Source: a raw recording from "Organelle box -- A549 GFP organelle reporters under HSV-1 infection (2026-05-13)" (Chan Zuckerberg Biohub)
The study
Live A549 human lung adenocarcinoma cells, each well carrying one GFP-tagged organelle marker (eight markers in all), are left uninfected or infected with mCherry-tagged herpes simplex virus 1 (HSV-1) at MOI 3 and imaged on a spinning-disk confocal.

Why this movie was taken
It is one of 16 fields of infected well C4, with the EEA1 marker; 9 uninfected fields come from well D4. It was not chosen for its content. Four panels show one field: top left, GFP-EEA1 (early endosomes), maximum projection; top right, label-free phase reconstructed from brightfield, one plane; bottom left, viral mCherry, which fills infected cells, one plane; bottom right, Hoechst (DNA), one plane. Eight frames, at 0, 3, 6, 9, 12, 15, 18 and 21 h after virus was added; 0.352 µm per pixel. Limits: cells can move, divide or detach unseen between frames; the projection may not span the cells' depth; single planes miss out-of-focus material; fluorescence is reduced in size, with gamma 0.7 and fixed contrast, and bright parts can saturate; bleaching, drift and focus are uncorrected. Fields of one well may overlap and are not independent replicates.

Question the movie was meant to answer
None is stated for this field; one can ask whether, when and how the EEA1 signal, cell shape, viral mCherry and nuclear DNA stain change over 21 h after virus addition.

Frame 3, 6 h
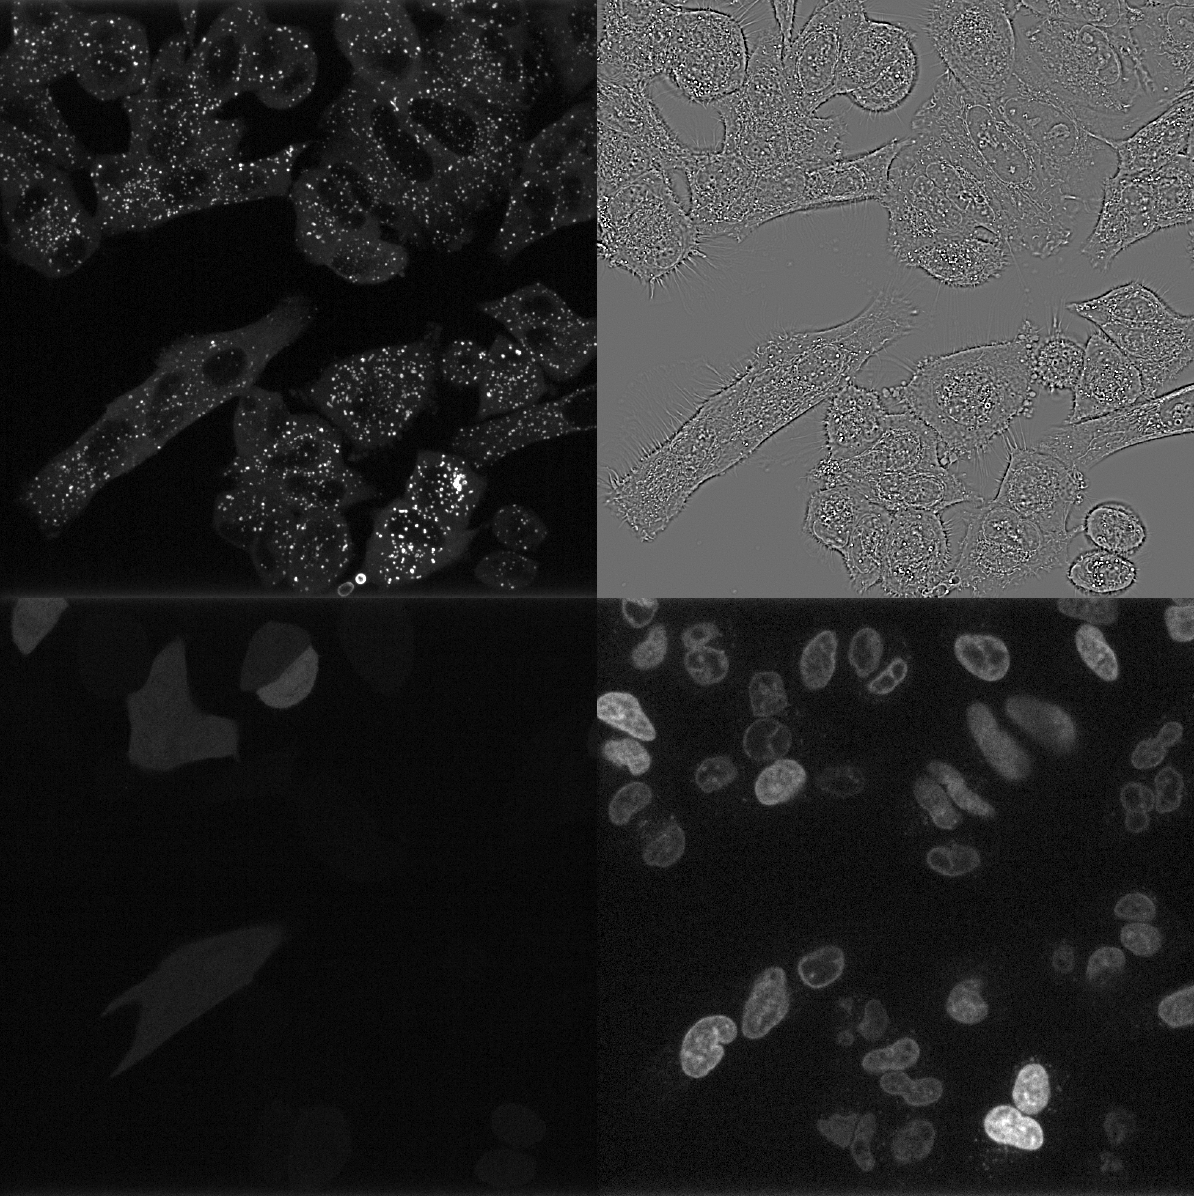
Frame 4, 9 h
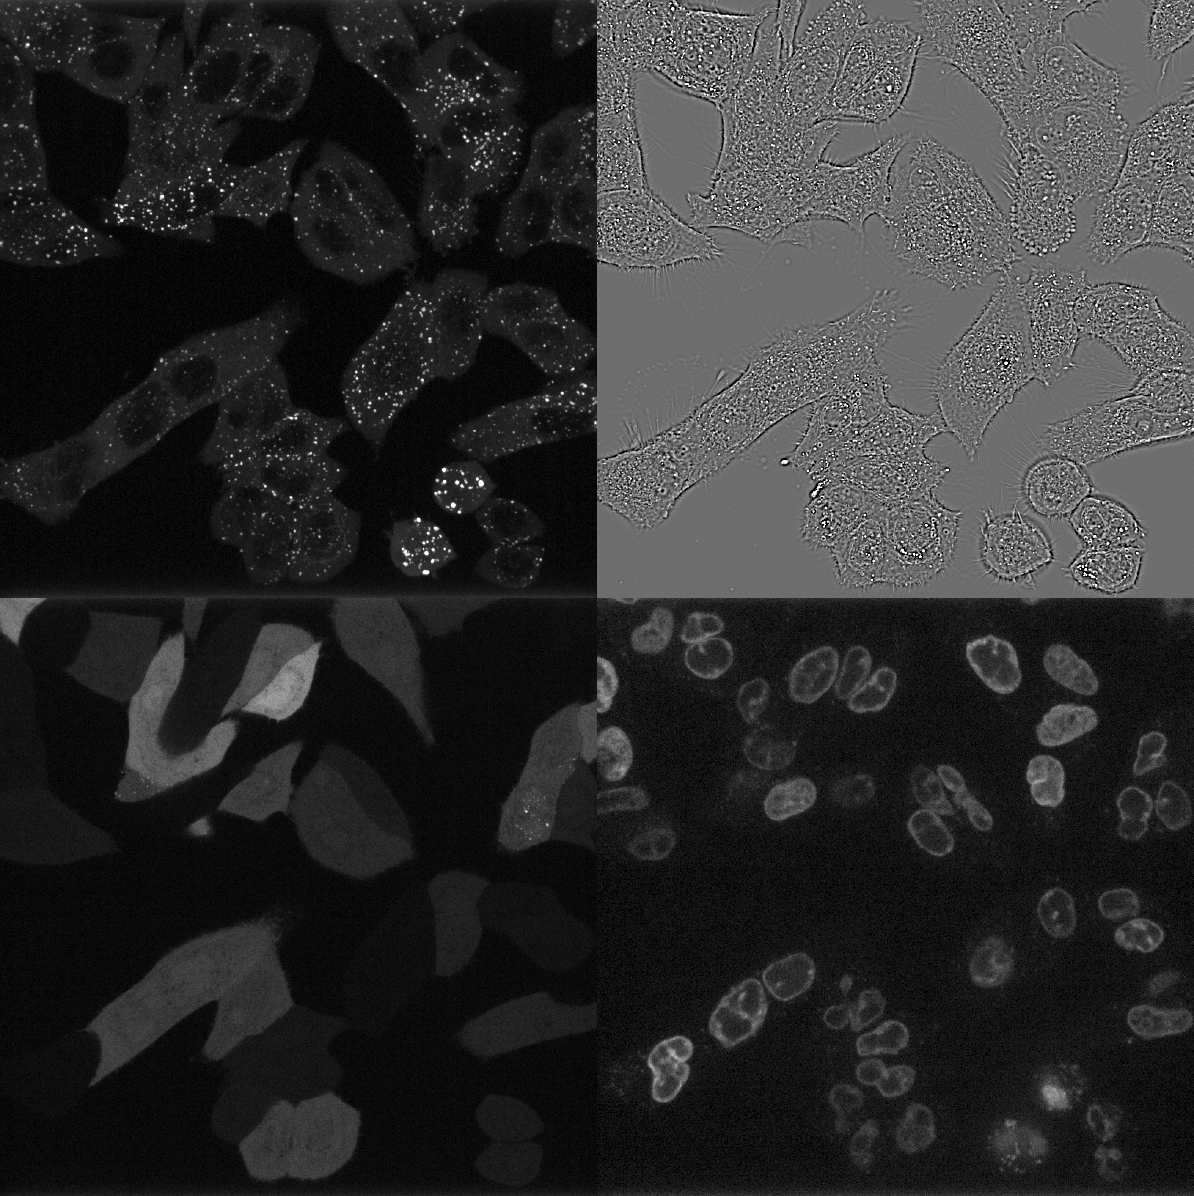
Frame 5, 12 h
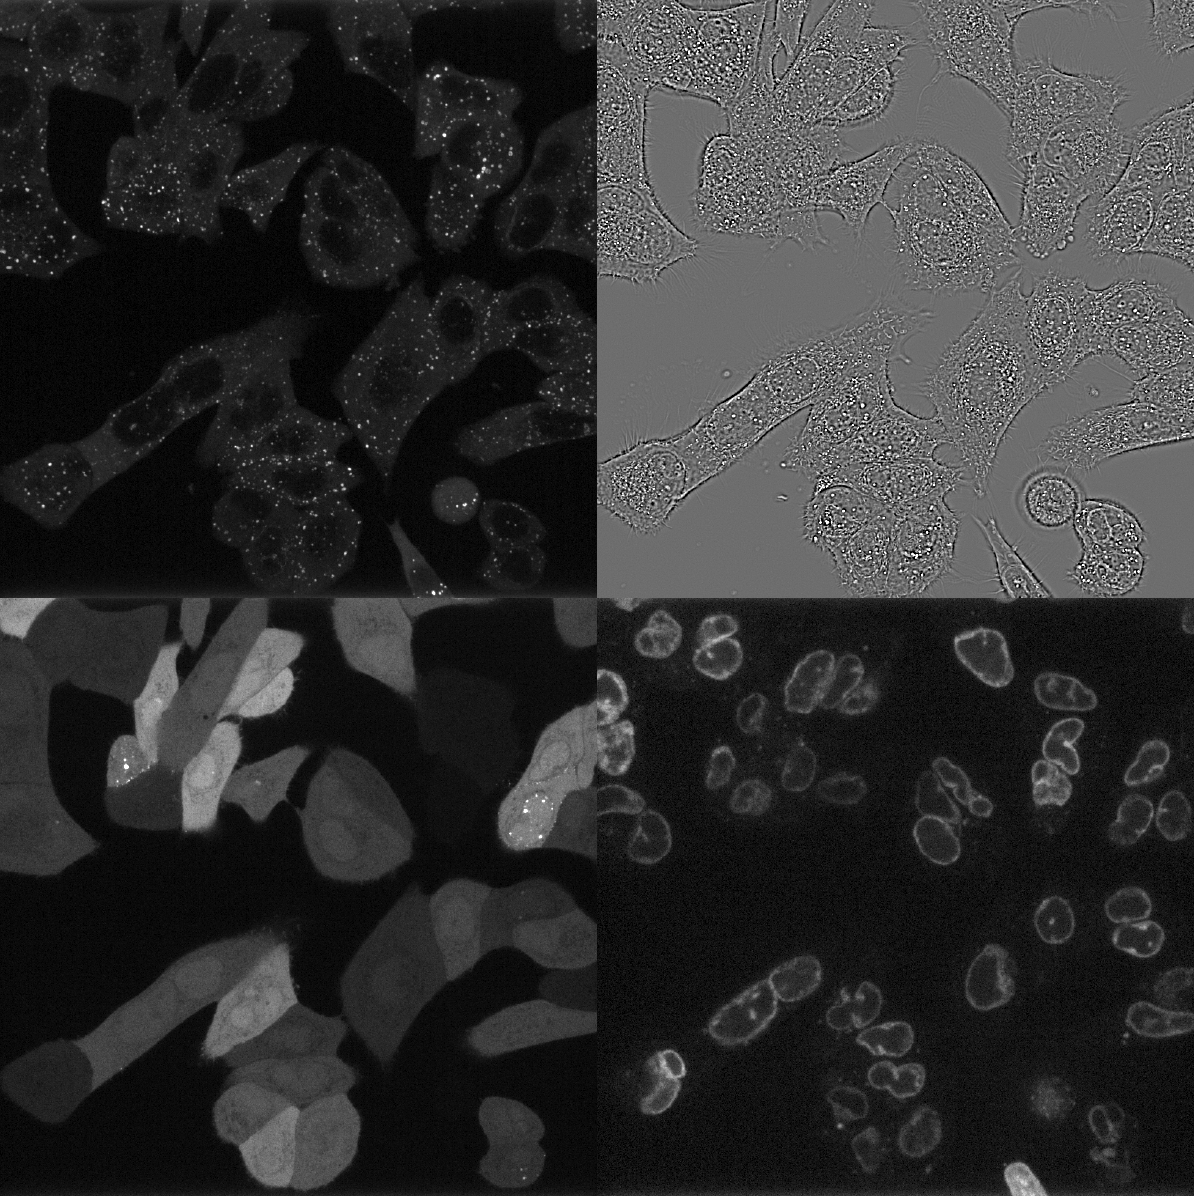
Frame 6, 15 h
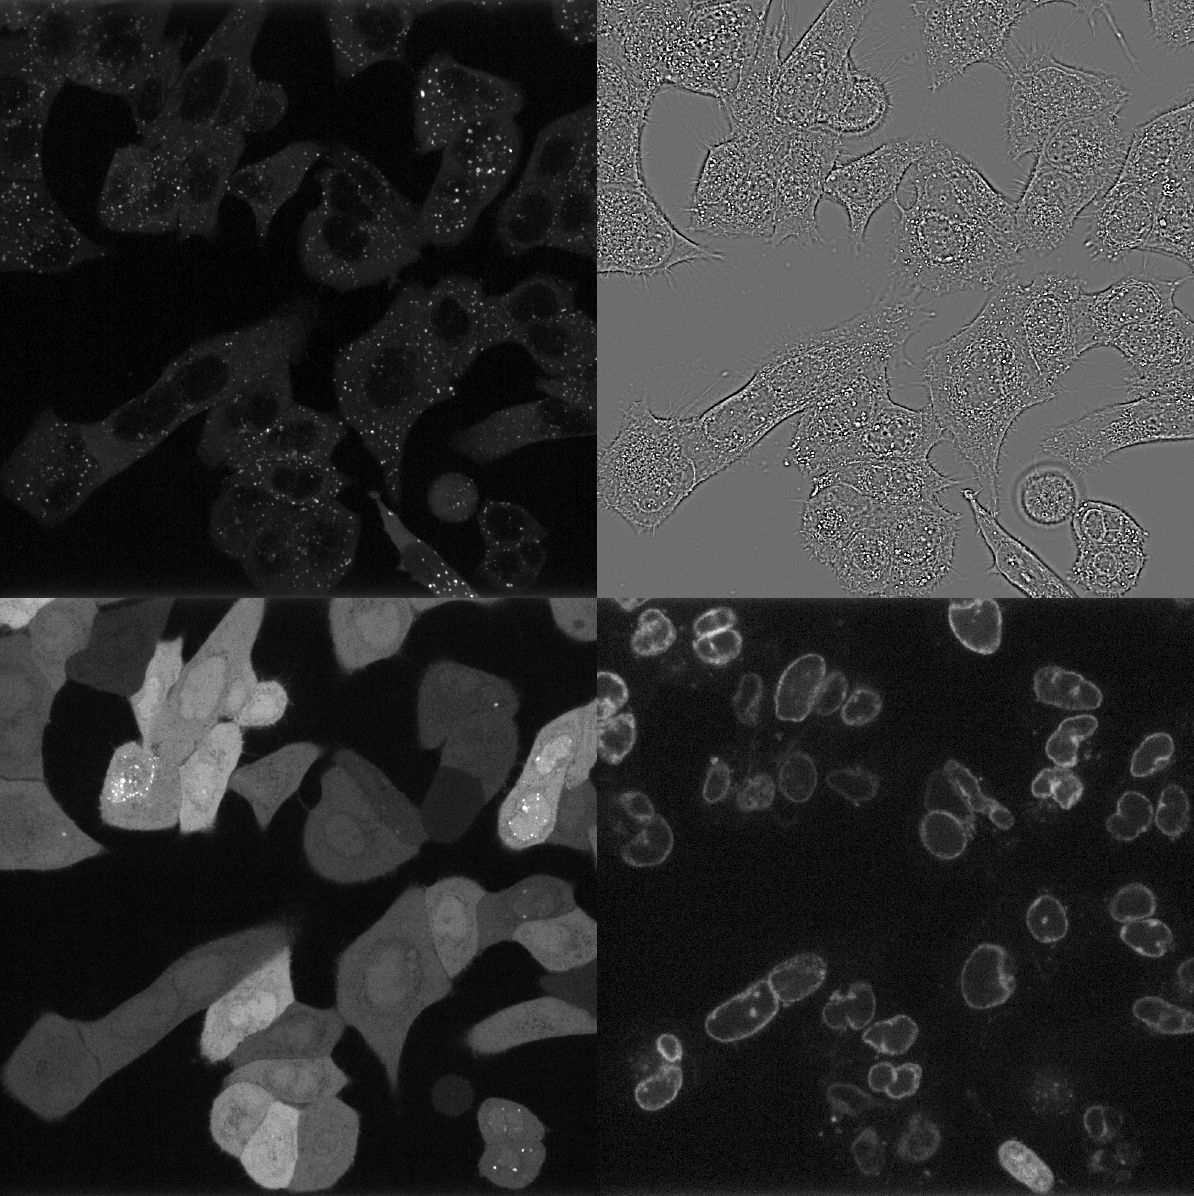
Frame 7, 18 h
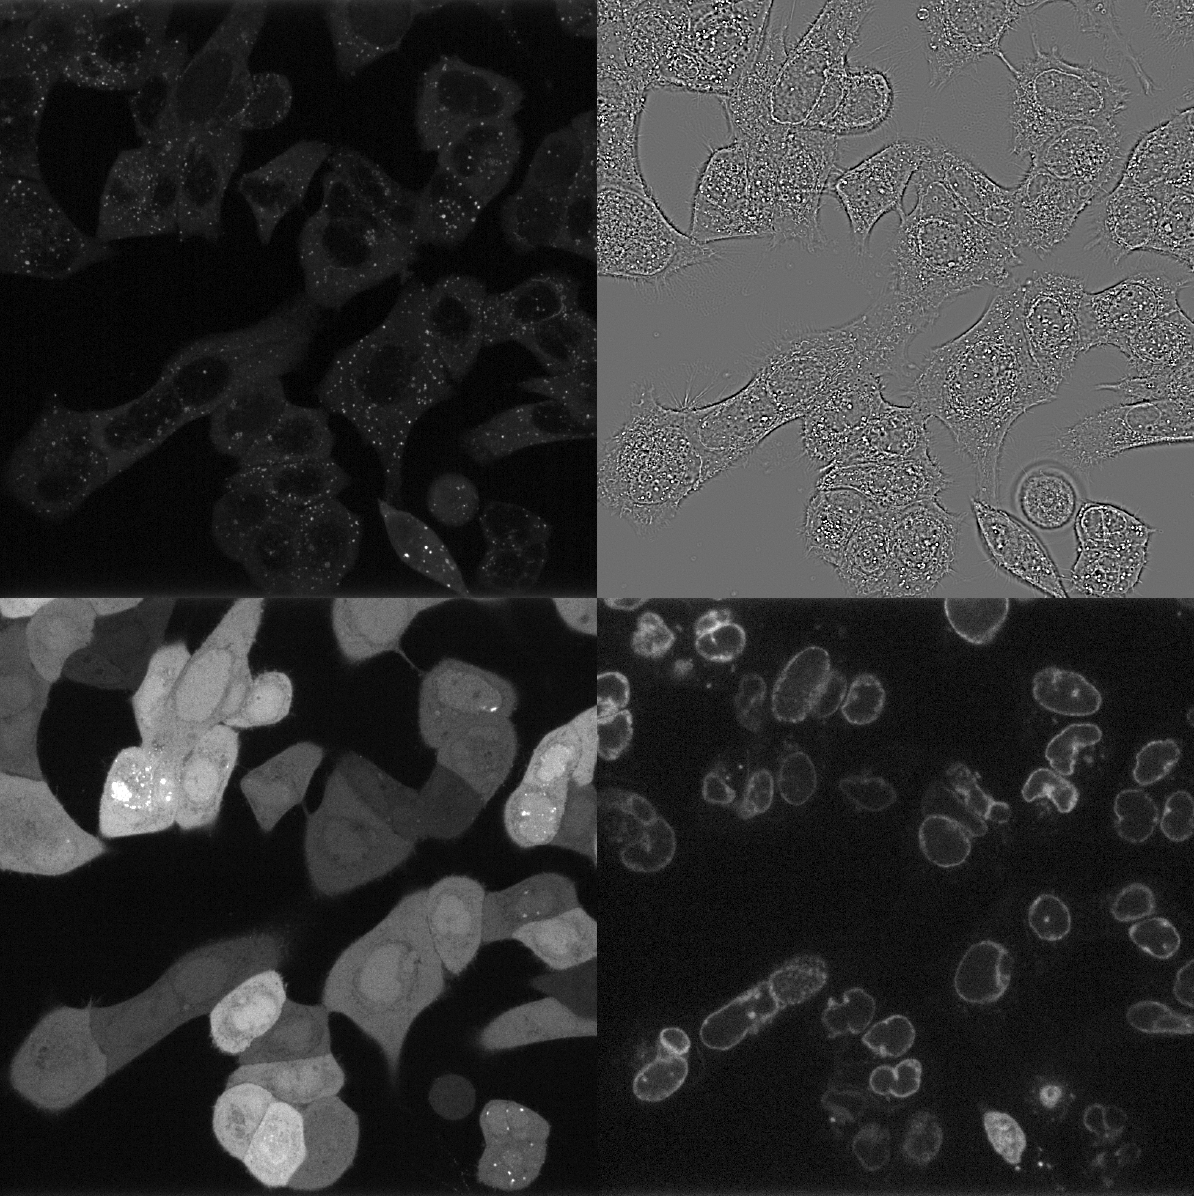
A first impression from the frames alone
Bright EEA1 puncta vanish cell by cell in step with viral expression, and late starters lose them late. Seen: at 9 h, cells with more mCherry hold fewer bright EEA1 spots, while the diffuse pool is nearly equal (notes). The upper-right group keeps dense large spots until its own mCherry rises, then loses them. Uninfected fields keep most of theirs (notes). The staggered timing makes each late cell an internal control against bleaching and medium effects. Inference: EEA1 detaches from membranes (less PI3P or Rab5-GTP), or endosomes shrink, or membrane is consumed in viral envelopment. The background predicts no such loss.

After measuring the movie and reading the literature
Early-endosome spots fade as herpes infection advances
In lung cells infected with herpes simplex virus, the bright dots that mark early endosomes fade in about five cells of six by 21 hours, tending to go sooner where viral genes switch on sooner, while uninfected cells in another well keep theirs.

Tests that would settle the cause (inactivated virus, shutoff-deficient virus, a PI3P or Rab5 probe, endogenous EEA1) cannot be run here, and the test of per-cell timing was clear in only one of three infected fields. The loss itself is solid.

EEA1 sits on early endosomes by binding PI3P and Rab5 (established knowledge). At 0 h the GFP-EEA1 spots are dense in both wells. By 21 h, 74 of 89 infected perinuclear rings have almost no spot signal, against 0 of 136 uninfected ones. Spot density falls from 43-52 to 4-8 per 1000 µm2 in three infected fields and stays at 44-48 in three uninfected fields. Artificially dimmed control frames keep far more weak spots than infected cells do, so bleaching or a threshold is not enough.

Within an hour of the clock, cells with more mCherry have less spot signal (rho about -0.3 to -0.5), with no link to the diffuse pool. Only 1 of 20 mCherry-negative rings at 9 h had lost its spots. The upper-right group, which expresses late, still has bright spots at 12-15 h and loses them at 18-21 h; a large neighbour loses most between 9 and 12 h as it turns red. Of 14 hand-followed cells, 13 lost spots after mCherry onset, typically 3 h later. Among 56 unselected chains, early starters are lower from 9 to 18 h and all groups meet at 21 h. The timing correlation is significant in C4_6 (p 0.035) but not in C4_3 or C4_1.

Several measurements limit the first reader's wording. Late starters already fade from 9 to 12 h while mCherry is barely up. Spots fall with time at any mCherry level. Sixteen of 130 strongly red rings at 12-15 h keep strong spots. So loss tends to follow viral expression, but a well-wide effect or infection earlier than mCherry can show also fits part of it.

The mechanism is open. From 6 to 12 h spots fall by 65% in C4_6 while floor-corrected diffuse signal hardly moves, which favours less EEA1 on membranes or smaller endosomes. Later the diffuse pool falls too, as host shutoff would predict, and it never rises, so detachment is not shown. Secretory disruption is plausible: brefeldin A lowers EEA1 vesicle number. A projection that misses part of thickened cells could add to the loss, but round cells at 9 h are full of spots and spread cells lose theirs.

No paper accompanies the record. The nearest study opened found EEA1 endosomes gathering beside the nucleus and respreading in staged HSV-1 cells, not vanishing; its EEA1 figure was not viewable. What remains new is a quantified near-loss in A549. One infected well, one control well, one tagged marker and 3 h sampling support it.

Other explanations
1. Clock-time effect of the infected well (paracrine signals, inoculum, general cytopathic change) rather than each cell's own infection stage: supported by the time trend at fixed mCherry, the early fall in late starters and the null per-cell tests in C4_3 and C4_1; against it are the same-hour mCherry link in three fields and C4_6 timing. About 25% as main cause; probably a contributor. mCherry also lags true infection, so unseen early infection could mimic it.
2. Falling EEA1 supply by host shutoff and turnover, membranes normal: floor-corrected diffuse falls about 71% by 21 h in C4_6. Against: spots fall 65% at 6-12 h with diffuse nearly flat. Alone about 25%.
3. Secretory disruption: brefeldin A, not endocytosis block, lowered EEA1 vesicle number in HeLa cells (PMC7194439). Compatible, untested.
4. Use of endosome membrane for virus wrapping: compatible, untested.
5. Spots outside the projected depth as cells retract and thicken: could add; round cells at 9 h are still full of bright spots and spread cells such as C and H lose theirs. Raw stacks unavailable. About 7%.
6. Bleaching, Hoechst toxicity, display threshold or saturation: controls lose about 8-15% of spots; dimmed controls keep weak spots. Under 5%; saturation would hide early loss, not create it.
7. Well difference: one well per condition; loss begins after 3 h from a matching start, so unlikely but not excluded.

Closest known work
Nearest: PMC7948757 (opened), timestamp HSV-1 in HFF cells. Rab4a, and EEA1 in fixed cells, gather at a juxtanuclear compartment in stages 2-3 and respread in stage 4. Same: stage-ordered early-endosome change in single HSV-1 cells. Differs: relocation, not loss, in the passages read; its Fig. S3B (EEA1) was not viewable. Left as new: large quantified loss of EEA1 spots in A549 with an uninfected comparison.
PMC9262197 (opened): more juxtanuclear vesicles of smaller mean size in HSV-1 infection; vesicle type unknown.
PMC7194439 (opened): brefeldin A lowers EEA1 vesicle number; no virus.
PMC7539533 (opened): 496 host proteins fall >2-fold in HSV-1 infection; EEA1 not found in the text, tables not seen.
PMC12607867 (opened): Rab5 on ICP0/CIN85 vesicles and exported depending on ICP0; no EEA1 loss in passages read.
PMC8262985 (opened): HSV-1 uses recycling endosome membranes; no EEA1 count.
PMC12346171 (opened): Rab5 with gD; no EEA1 count.
PMC8946653 (abstract only): Vps34 inhibition releases PI3P-binding modules; no HSV.

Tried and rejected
Watershed cells including nuclei over-split nuclei and rims and gave weak correlations; replaced by nucleus-excluded tiles, hand-followed cells and unselected rings and chains. First script failed on a missing function. The 10-cell onset set was selective; redone with 14. The remaining two of 16 labelled cells give no loss time: the spindle cell stays at or near zero mCherry and keeps bright spots, and R2 was seen once. Pure dimming and threshold loss rejected. Raw diffuse overstated selectivity because of a floor; corrected. Juxtanuclear clustering was not measured; by eye no bright juxtanuclear mass in C4_6.

